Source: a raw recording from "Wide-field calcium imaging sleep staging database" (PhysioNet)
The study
A collection of wide-field GCaMP recordings from 12 mice at 16.81 Hz, with each 10 s epoch scored by the authors as wake, NREM sleep, REM sleep or artefact. As the database title says, it is meant for sleep staging from such imaging.

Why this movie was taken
It is one minute of one recording among many, chosen to include a change of scored state if there was one, not for any particular event; it may be uneventful. It shows live GCaMP (calcium indicator) signal over the whole dorsal cortex, as processed by the authors; single cells are not resolved. Scored states: 0-10 s NREM, 10-20 s awake, 20-30 s REM, 30-40 s awake, 40-50 s awake, 50-60 s NREM. No stimulus is mentioned; the exact genotype is not given. Single panel, front of the brain apparently up. Mid-grey is baseline, white +2.5%, black -2.5%; outside the brain is black. The whole-brain mean appears to have been removed, so shared slow waves are hidden and regions can look opposed. 504 frames cover 60 s (about 0.12 s apart), each the mean of 2, though the file check finds only about 252 distinct. Enlarged 4-fold; scale not recorded. One contrast for the whole movie, not comparable with other movies.

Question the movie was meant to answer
What spatial and temporal patterns of cortical calcium signal are seen during this minute, and do they differ between the scored states?

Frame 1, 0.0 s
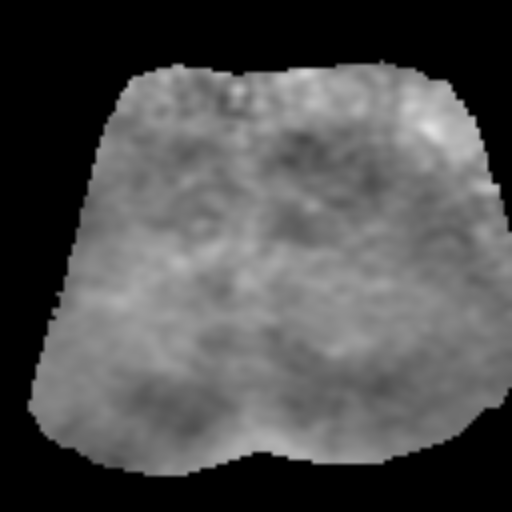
The mouse's dorsal cortex is seen from above as two hemispheres, with frontal and motor areas at the front, somatosensory cortex along the middle and sides, retrosplenial cortex beside the midline and visual cortex at the back. When neurons fire, calcium enters through voltage-gated channels and GCaMP brightens, so each point reports the pooled activity of many cell bodies and processes, slowed by the indicator. Long-range cortical, callosal and thalamic connections normally make matching areas of the two hemispheres rise and fall together. In other work, NREM neurons alternate between depolarised up states and silent down states, producing slow waves that sweep the cortex, while acetylcholine and other modulators suppress these in wake and REM. The recording asks whether such differences show across scored states.

This epoch is scored NREM, and the cortex is only weakly differentiated here. Activity is relatively low in visual cortex of both hemispheres and in medial frontal-motor cortex, more strongly on one side, and relatively high at that hemisphere's anterolateral edge, with much of the central cortex near baseline. The paired posterior dips fit bilateral coupling. Because the brain-wide mean appears to be removed, a low region may simply lag the rest, and one frame cannot reveal a slow wave.

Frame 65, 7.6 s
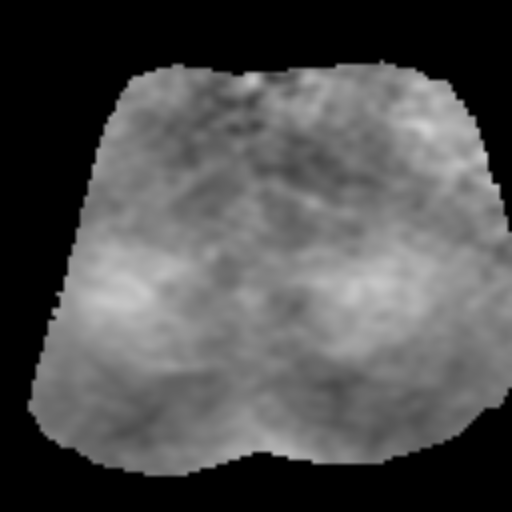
Still in scored NREM, the cortex repeatedly reorganises front to back, with matching areas of the two hemispheres changing largely together. Motor cortex first drops about 1% below the brain-wide mean near 1.9 s while somatosensory, parietal and visual cortex rise; within a second this reverses, visual cortex sinking and the front recovering by 2.9 s. A second motor low forms by about 4 s and then moves. From posterior motor cortex at 4.3 s it advances into frontal cortex by 6.4-7.1 s, the active zone follows it forward, and visual cortex falls below the mean behind. By now the contrast has eased, leaving paired highs in somatosensory and adjoining parietal cortex and paired lows in visual cortex.

This symmetry points to callosal links and shared thalamic input recruiting both hemispheres. The forward drift over about 2.5 s could be a travelling pattern of up and down states; voltage imaging of mice emerging from anaesthesia found waves running from visual to motor areas (PMC5401891). It is probably too slow for one such wave, and with the shared signal removed, successive local changes could look alike.

The one-sided anterolateral high noted earlier comes and goes while its opposite counterpart does not match it, so it may be partly an optical or blood-related edge effect rather than neuronal activity.

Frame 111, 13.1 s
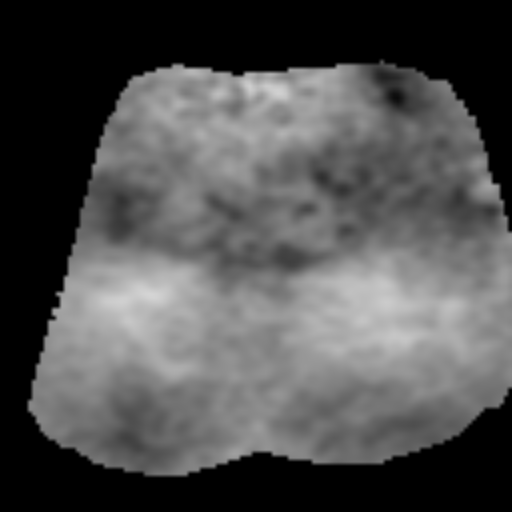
As scoring passes from NREM to wake at 10 s, posterior cortex keeps its pattern while frontal cortex reorganises. Medial frontal cortex dipped deepest at about 9.4 s, just as the paired somatosensory-parietal highs peaked. Around 10.4 s those highs spread across the midline, and by 11.3 s the contrast had weakened. By 13.1 s the front has risen near the midline and on one side, and a low band crosses posterior motor and anterior somatosensory cortex, bordering the still-active paired areas behind. Visual cortex stays relatively low.

Persistence across the score boundary suggests this bilateral coupling is not unique to NREM. Arousal inputs or movement may be driving the frontal change, but behaviour is not shown, and with the mean removed the band may simply have risen less than its neighbours.

The one-sided anterolateral high has now mostly reversed to a low, so a fixed edge effect cannot explain it alone. Thin vessel-like streaks in frontal cortex leave blood or motion signals possible.

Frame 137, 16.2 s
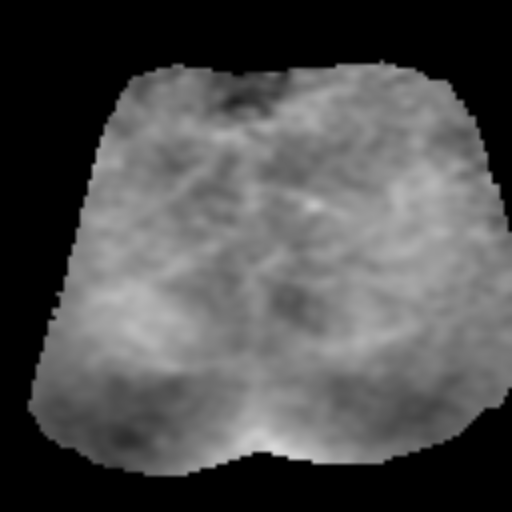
Within scored wake, the front-to-back division breaks down as motor and anterior somatosensory cortex return toward the brain-wide mean. The low band crossing them is strongest until about 13.9 s, splits into paired motor patches that are still clear at 14.4 s, and fades only by about 15.4 s, while the paired somatosensory-parietal highs weaken without vanishing. By 16.2 s lateral somatosensory cortex has also risen, more clearly on one side. A recovery over one to two seconds in both hemispheres probably reflects shared thalamic or arousal input evening out regional activity, though the highs falling and the band rising are partly coupled by the mean removal.

Between about 13.5 and 14.0 s, the anterior midline edge flips from high to low and posterior midline cortex, probably retrosplenial, rises; both changes persist. Retrosplenial neurons may have become more active, but large veins run along the midline, and thin vessel-like streaks reappear in frontal cortex, so a blood or movement signal is a serious alternative, especially at the front.

Visual cortex stays low in one hemisphere, while its partner comes up to the mean around 13.6-14.4 s before both sink together by 16.2 s. Paired visual lows also occurred in NREM, so that feature does not separate the two states here.

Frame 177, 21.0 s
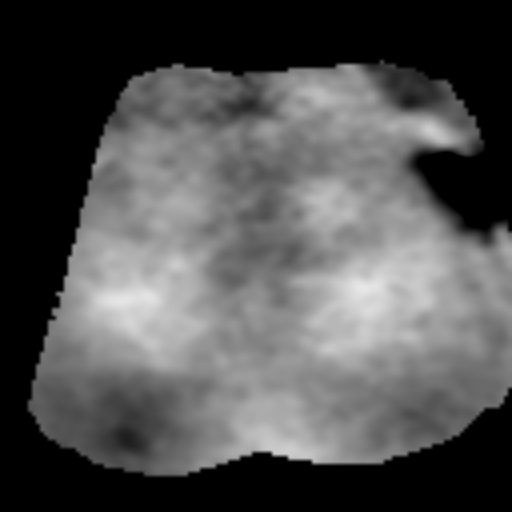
Through the end of scored wake, the cortex reorganises into a medial-to-lateral pattern, with somatosensory and adjoining motor cortex rising on both sides while a strip flanking the midline stays low. The pattern is clear by 17.8 s, weakens at 18.6 s and is strongest at 19.4 s, when visual cortex also dips. This waxing and waning in both hemispheres suggests shared callosal and thalamic drive. One hemisphere's anterior high is stronger, so the coupling is not perfect. Posterior midline cortex does not hold a steady high, as it fades by about 17.4 s and partly returns only from 20.1 s.

REM scoring starts at 20 s without an abrupt switch: the somatosensory highs and visual lows continue. Over the first second, however, visual cortex eases toward the mean, more in one hemisphere, as the posterior midline rises and the medial motor strip sinks. In other mouse imaging, visual and retrosplenial cortex become more active in REM (PMC9653484), so this drift fits weakly, though visual cortex is still low. Adjacent bright and dark spots at one anterolateral edge give way by 20.8-21.0 s to a sharply bounded, off-scale dark patch. This is probably a paw, whisker or other obstruction, not silenced neurons. Such movement would fit uneasily with REM atonia, though behaviour is unseen, and the patch could lift other regions through mean removal.

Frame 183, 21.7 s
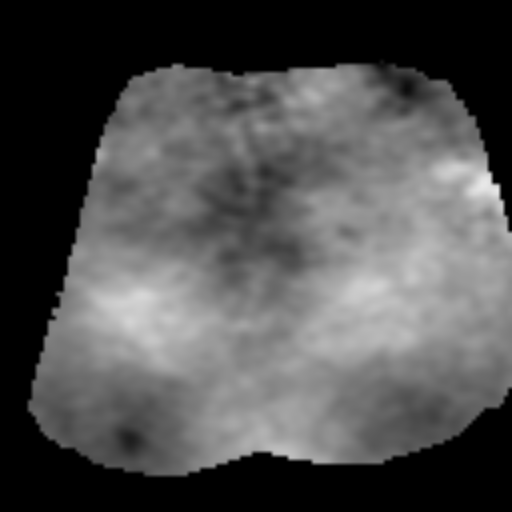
The paired somatosensory-parietal highs and visual lows outlast the dark anterolateral patch, so that disturbance did not create the cortical pattern. The patch shrinks at 21.1 s and is essentially gone by 21.2 s, faster and more sharply than calcium or blood signals would be expected to recover, which strengthens the case for a passing obstruction. The edge there then brightens from 21.4 s, possibly more movement or stray light rather than neurons firing. I earlier called movement awkward for REM, but brief twitches interrupt REM atonia in other work, so it does not decide the state.

Medial motor cortex meanwhile sinks further below the brain-wide mean, most clearly from 21.6 s, and the low spreads into one hemisphere's motor area. Reduced local drive is possible, but vessel-like streaks here keep blood or motion signals in play. The somatosensory highs soften slightly, as mean removal could produce once the patch leaves. Posterior midline cortex, probably retrosplenial, stays modestly high, with no distinct REM pattern yet.

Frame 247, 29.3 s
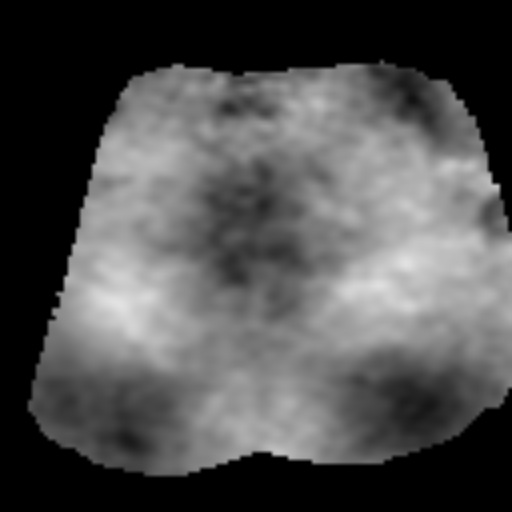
Through most of the scored REM epoch, the cortex holds its medial-to-lateral division and deepens it. Medial motor cortex and the midline strip behind it stay low, while lateral motor cortex brightens on both sides from about 24 s and joins the somatosensory highs. Visual cortex sinks further over the same seconds, most deeply in one hemisphere by 29.3 s. Shared thalamic or neuromodulatory drive to lateral sensorimotor areas could sustain this, though mean removal can exaggerate the opposing lows.

In other mouse imaging, REM recruits retrosplenial and visual cortex. Here posterior midline cortex, probably retrosplenial, stays modestly high but visual cortex does not, so the match is only partial. Because the pattern began in scored wake, it does not mark REM onset.

One hemisphere's lateral edge flares off scale at 23.0 s, brightens further back at 25.5 s, then carries a small dark spot from 26.8 s. With fan-like streaks at 28.0 s, this suggests movement or stray light, so the stronger high on that side is not safely neuronal.

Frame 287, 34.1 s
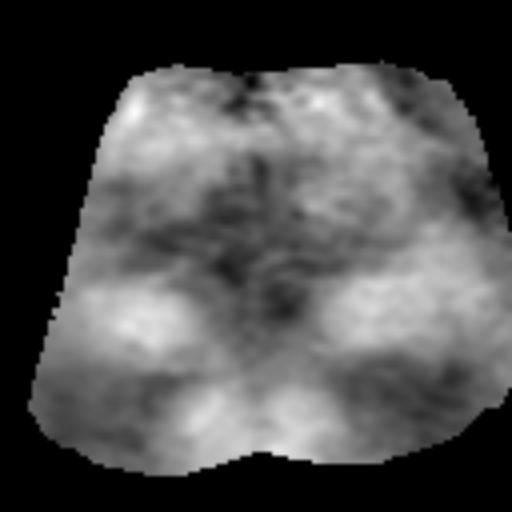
Scored wake begins at 30 s, but the REM-like pattern first intensifies and reorganises only about three seconds later. The paired somatosensory-parietal highs peak near 31.7 s, then weaken. By 33.3 s the medial low widens into one hemisphere's motor cortex, and by 34.1 s it crosses posterior motor and anterior somatosensory cortex on both sides while frontal motor cortex rises ahead of it. Because each score covers 10 s, the arousal itself may have come later than the boundary.

A similar low band crossed this cortex around 13 s, also early in scored wake, so arousal or movement may recruit frontal motor areas this way; two examples cannot establish it.

Posterior midline cortex, probably retrosplenial, climbs from 32.6 s into paired highs stronger than in scored REM, weakening any reading of its elevation as REM-specific. Visual lows ease slightly. Streaks around the midline and the shifting dark lateral edge keep blood and motion signals possible, and mean removal may exaggerate these opposing changes.

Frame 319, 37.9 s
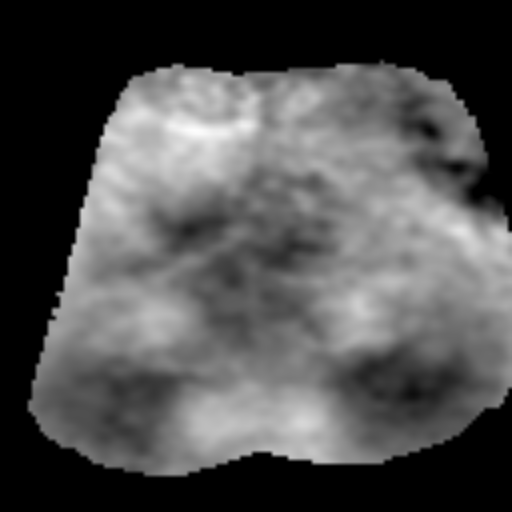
During scored wake, the paired somatosensory-parietal areas first focus their activity, then weaken. Their highs contract into matching compact patches, strongest around 35.4 s, and fade substantially by 37.9 s without being lost, while visual cortex sinks again from 36.6 s, most deeply in one hemisphere. The matched contraction and fading suggest shared callosal or thalamic drive being partly withdrawn, though mean removal may exaggerate the visual lows. Posterior midline cortex, probably retrosplenial, stays high on both sides throughout, so its elevation does not simply follow the somatosensory highs and is again not confined to scored REM.

The low crossing motor and anterior somatosensory cortex breaks up, leaving a focal low in one hemisphere and a medial remnant. Frontal activity becomes lopsided; the sharp bright line there by 37.9 s suggests vessel or tissue movement, weakening my idea of arousal-driven motor recruitment. The sharply bounded, off-scale anterolateral shadow returns by 36.6 s and then shrinks, resembling the 21.0 s obstruction and suggesting movement in both scored states.

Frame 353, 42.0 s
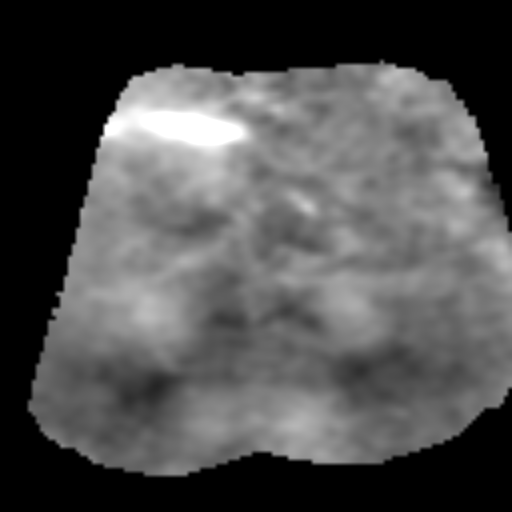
During continued scored wake, the paired somatosensory-parietal areas dip, recover and soften again. Their compact highs are weakest near 38.3 s, strengthen to a peak around 39.3 s, more in one hemisphere, and fade by 40.7-41.1 s, after which only the other side has begun to rise. Visual lows remain deep until 40.0 s, then ease on both sides, and the posterior midline highs, probably retrosplenial, weaken by 42.0 s. Activity is therefore becoming more even across posterior cortex, perhaps as shared thalamic or arousal drive subsides. Subtracting one mean would shift every area equally, so it would not alone shrink these differences, though regression could. No switch in pattern marks the 40 s scoring boundary, where wake simply continues.

The anterolateral shadow re-expands from about 38.4 s, is largest around 39.2-40.2 s and is no longer off scale after 41.4 s. Opposite it, a sharply bounded, off-scale bright band opens across frontal cortex at 38.0 s, is widest near 40 s and shrinks after the shadow. Their overlap suggests one bout of movement altering the light on both sides, so the band is probably not frontal neurons firing. Easing posterior contrast may reflect the movement ending.

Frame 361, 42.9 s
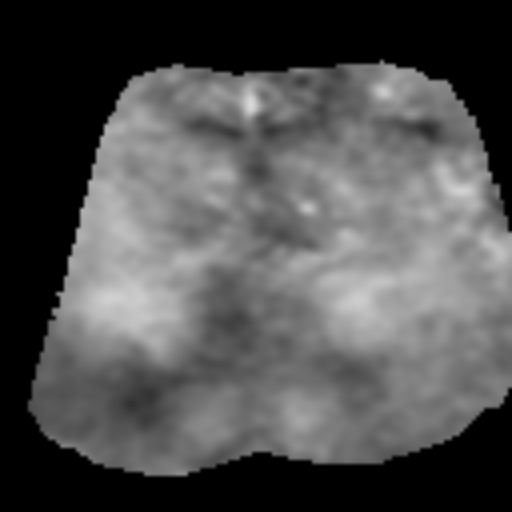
During continued scored wake, the paired somatosensory-parietal areas re-engage one after the other. The high in the bright band's hemisphere is already strengthening when its partner begins to rise from about 42.5 s, and both are similarly strong and reach laterally by 42.9 s. The late convergence suggests shared callosal or thalamic drive, though the staggered start means it did not act on both sides at once. Losing the off-scale frontal band would lift every area through mean removal, but a uniform lift would not explain why visual cortex stays deeply low in the band's hemisphere while it eases in the other. The renewed contrast weakens my earlier suggestion that posterior activity was evening out as movement ended.

The band shrinks steadily, loses its last off-scale part just after 42.5 s and is gone by 42.8 s, too abruptly for indicator decay, supporting a light or movement source. Thin dark arcs meanwhile sharpen across frontal cortex in both hemispheres, meeting near a bright midline spot. Their shape suggests surface veins, seen through a small tissue shift or a change in blood volume, rather than a line of silenced neurons. Posterior midline cortex, probably retrosplenial, remains only modestly high.

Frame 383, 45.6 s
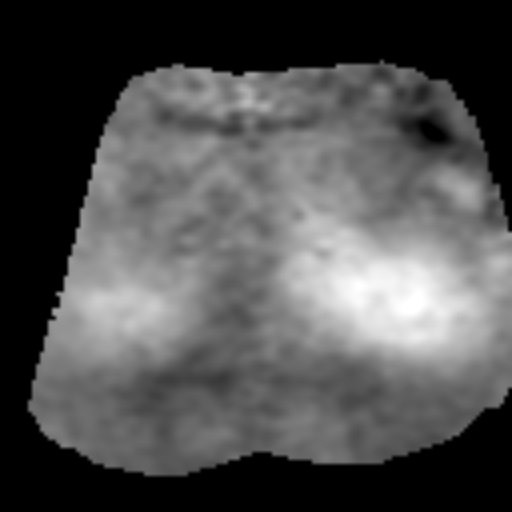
During continued scored wake, somatosensory cortex becomes strongly lopsided in two steps. Both sides surge together to a peak at 43.5 s, with the anterolateral shadow's hemisphere only moderately ahead. Both then ease, but from about 44.7 s that hemisphere surges again to about 2% above the mean while its partner stays near half that height. Shared callosal or thalamic drive, which I proposed at 42.9 s, could serve the first surge but cannot explain the second alone. One-sided sensory input from the opposite body side, or self-movement, could add local firing, but behaviour is unseen. Mean removal may dim the weaker side but would not create the difference.

The rise over half a second or so and broad, soft-edged shape fit neuronal calcium better than blood flow or the earlier sharp obstructions. Its strongest point switches back and forth between a medial and a more lateral spot, standing at the lateral one by 45.6 s as the high also extends toward the midline. This fits neighbouring parts of the body map waxing and waning within one active region rather than a steady march across it.

Visual cortex's deep one-sided low eases by 43.8 s, and the posterior midline highs, probably retrosplenial, fade by 45.1 s. The frontal vein-like arcs sharpen, then weaken, while the shadow deepens, so movement probably continues.

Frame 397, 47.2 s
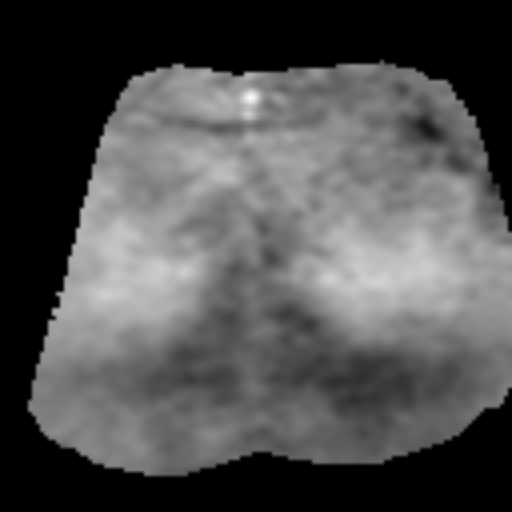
Still in scored wake, somatosensory cortex returns from one-sided to nearly balanced activity. The surging hemisphere holds its height until about 46.0 s and then fades over roughly a second, its lateral part first, while its partner stays almost level and extends forward by 47.2 s. Balance therefore returns because one side falls, not because the other catches up. This gradual, soft-edged fall fits waning local firing plus indicator decay, perhaps as one-sided sensory or movement-related drive ends and shared bilateral drive dominates again.

The strongest point is back at the medial spot by 46.0 s and stays there as the high fades, consistent with brief fluctuations within one active region.

Anterior to visual cortex and beside the posterior midline, probably including retrosplenial cortex, lows deepen from 46.6 s, more on the formerly surging side. Paired motor dips from 46.2 s largely resolve by 47.2 s. The shadow shrinks, but the frontal vein-like arc and midline spot sharpen again, so movement or blood signals persist there.

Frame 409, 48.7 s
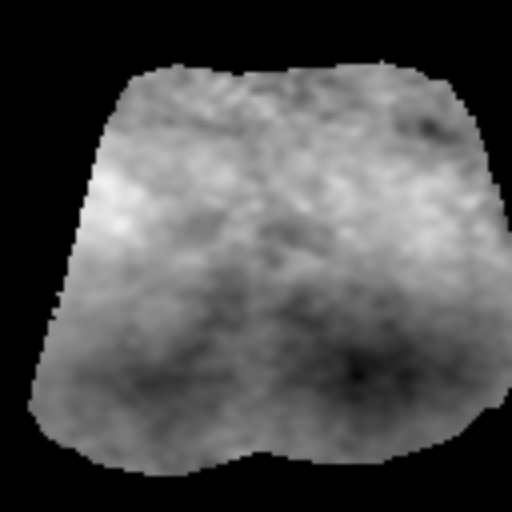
The cortex shifts its activity forward: the paired somatosensory-parietal highs fade while anterior somatosensory and adjoining motor cortex rise on both sides. The older highs hold until about 47.7 s and weaken by 48.2 s, and the front highs are clear by 48.4 s and stronger at 48.7 s, replacing paired lateral motor dips seen at 47.5-48.0 s. In the less visually suppressed hemisphere, the posterior high lingers in place as a separate lateral high appears, which favours a handover between areas over one travelling wave.

Bilateral recruitment probably reflects shared thalamocortical and callosal drive, perhaps to forelimb, face or mouth areas during movement, though behaviour is unseen. The brightest high abuts the brain's lateral edge, so stray light may add to it.

Visual cortex falls further, mainly on one side, and its low spreads into parietal cortex. Mean removal may exaggerate this, but not its asymmetry. The anterolateral shadow and frontal vein-like arc weaken, so they do not explain the broad rise. This reorganisation precedes the NREM scoring boundary at 50 s.

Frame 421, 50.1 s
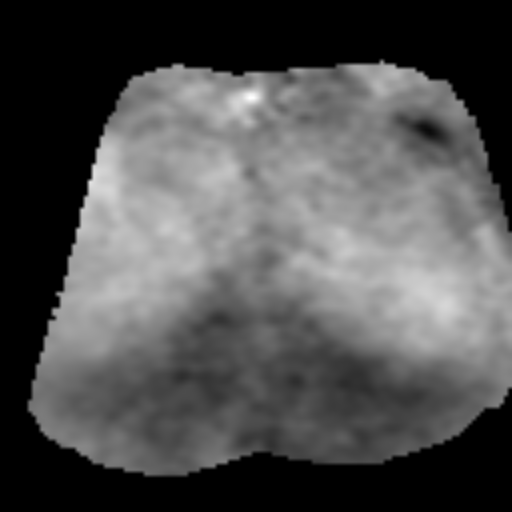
Activity returns from anterior somatosensory and motor cortex to more posterior somatosensory areas, so the forward shift was a transient lasting about a second. The front highs peak around 48.9-49.1 s, then fade. In the more visually suppressed hemisphere, lateral somatosensory cortex fills in backward from 49.1 s and forms a distinct posterior high by 49.6-49.9 s, probably in or near whisker cortex. Its partner rises more diffusely as its edge high fades. This sequence could be a travelling wave, which in other work often runs front to back in NREM, or successive thalamocortical recruitment; the unequal hemispheres argue against one uniform sweep.

Visual cortex's one-sided low eases while posterior midline cortex, probably retrosplenial, sinks, leaving a more symmetric posterior low. Mean removal cannot make neighbouring areas change oppositely by itself. The reorganisation starts before the 50 s NREM boundary, so it does not mark a switch there. The deepening anterolateral shadow and brightening frontal midline spot suggest continuing movement or optical change.

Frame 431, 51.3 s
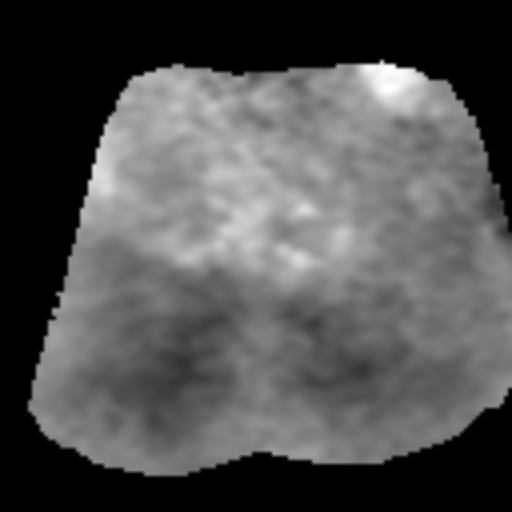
In the first second of scored NREM, sensorimotor activity shifts from lateral to medial areas. The paired lateral somatosensory highs fade gradually from about 50.5 s, while posterior motor and adjoining medial somatosensory cortex, probably hindlimb and trunk areas, brightens beside the midline from 50.9 s and stands out by 51.3 s. This reverses the medial-low, lateral-high pattern of scored REM, but highs also met across the midline near 10.4 s in scored wake, so it is not NREM-specific. The lateral areas may be entering a down state as medial ones become active, though changing thalamic drive could do the same.

Posterior midline cortex, probably retrosplenial, recovers toward the mean, splitting the posterior low into two. In the hemisphere without the shadow, that low spreads forward into somatosensory cortex by 51.3 s, so uniform mean removal cannot explain the whole rearrangement.

The shadow fades abruptly by 50.7 s as a bright patch grows at the nearby frontal edge, suggesting movement or stray light; fine vessel-like texture also leaves some blood or motion contribution to the medial high possible.

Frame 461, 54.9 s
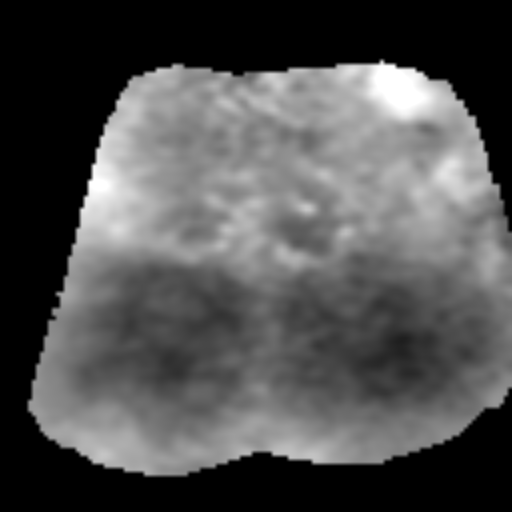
In scored NREM, the cortex falls into a front-to-back division: parietal, posterior somatosensory and part of visual cortex sink together on both sides, while sensorimotor areas ahead stay near or above the mean. The low is broad by 52.7-53.1 s, then eases first in the hemisphere opposite the frontal bright patch and only about a second later on the patch side, so the contrast is weakest near 54.3 s. It deepens again by 54.9 s, most strongly on the patch side. Lateral sensorimotor highs weaken and return on a similar schedule. Repeated bilateral down states could produce this fluctuation, but one return does not establish a rhythm, and mean removal exaggerates the opposition.

The first NREM epoch showed somatosensory-parietal highs with frontal lows, so no single map defines NREM here.

The medial high's broad glow fades while its bright spots and ring-like textures stay fixed, so I gave neuronal recruitment there too much weight; vessels or tissue movement probably contribute. A sharply bounded, off-scale dark patch flashes for one frame at the patch side's anterolateral edge at 52.6 s, probably another passing obstruction and thus movement within scored NREM. The frontal patch fades, then returns off scale by 54.9 s amid changing dark streaks, suggesting further optical disturbance.

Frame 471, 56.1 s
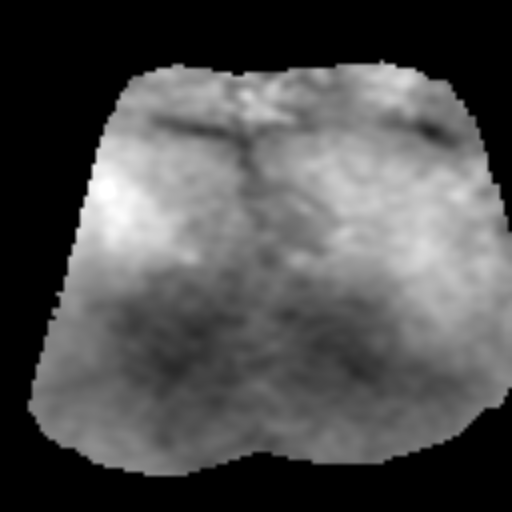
Still in scored NREM, lateral somatosensory cortex escapes the posterior low and then becomes active on both sides. In the frontal-patch hemisphere the low retreats from its lateral side toward the midline between 55.2 and 55.8 s, leaving a compact parietal-medial visual remnant. By 56.1 s lateral sensorimotor areas are high in both hemispheres, while visual cortex and the midline strip sink. The lateral areas may be leaving a down state before medial ones, or regaining thalamic drive. The plain front-to-back division was therefore transient. A medial-low, lateral-high arrangement like that of scored REM now appears in NREM, so it does not distinguish the two.

The frontal patch shrinks over the same interval, and its loss could lift other areas through mean removal, but not lower visual cortex. Vein-like frontal arcs and a midline line, probably the sagittal sinus, darken from 55.2 s, so movement or blood-volume change may contribute to the midline low.

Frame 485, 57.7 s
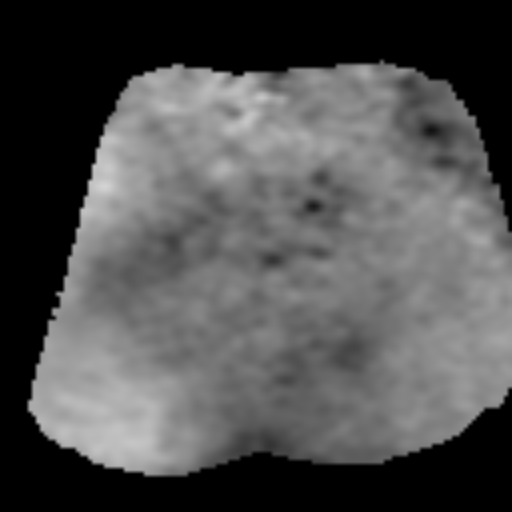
In scored NREM, the cortex goes through one more front-to-back opposition and then evens out. The contrast eases at 56.3 s, then by 56.7 s lateral sensorimotor areas peak on both sides as visual and parietal cortex sink, deepest in the frontal-patch hemisphere. All of this fades over about 0.8 s, leaving most areas near the mean by 57.7 s. The smooth bilateral fall fits waning sensorimotor firing as posterior neurons leave a down state. A flat map need not mean silence, since a slow wave shared by all areas would be hidden.

Recovery is unequal: opposite the patch, lateral visual cortex rises from 56.9 s and ends above the mean, while somatosensory cortex ahead of it dips. This may be a local or travelling up state, though the direction is unclear.

The vein-like arcs fade as the posterior low deepens, so they do not explain it. Fixed dark spots near the midline in motor cortex, and the now-dark frontal patch, still suggest vessels or movement.

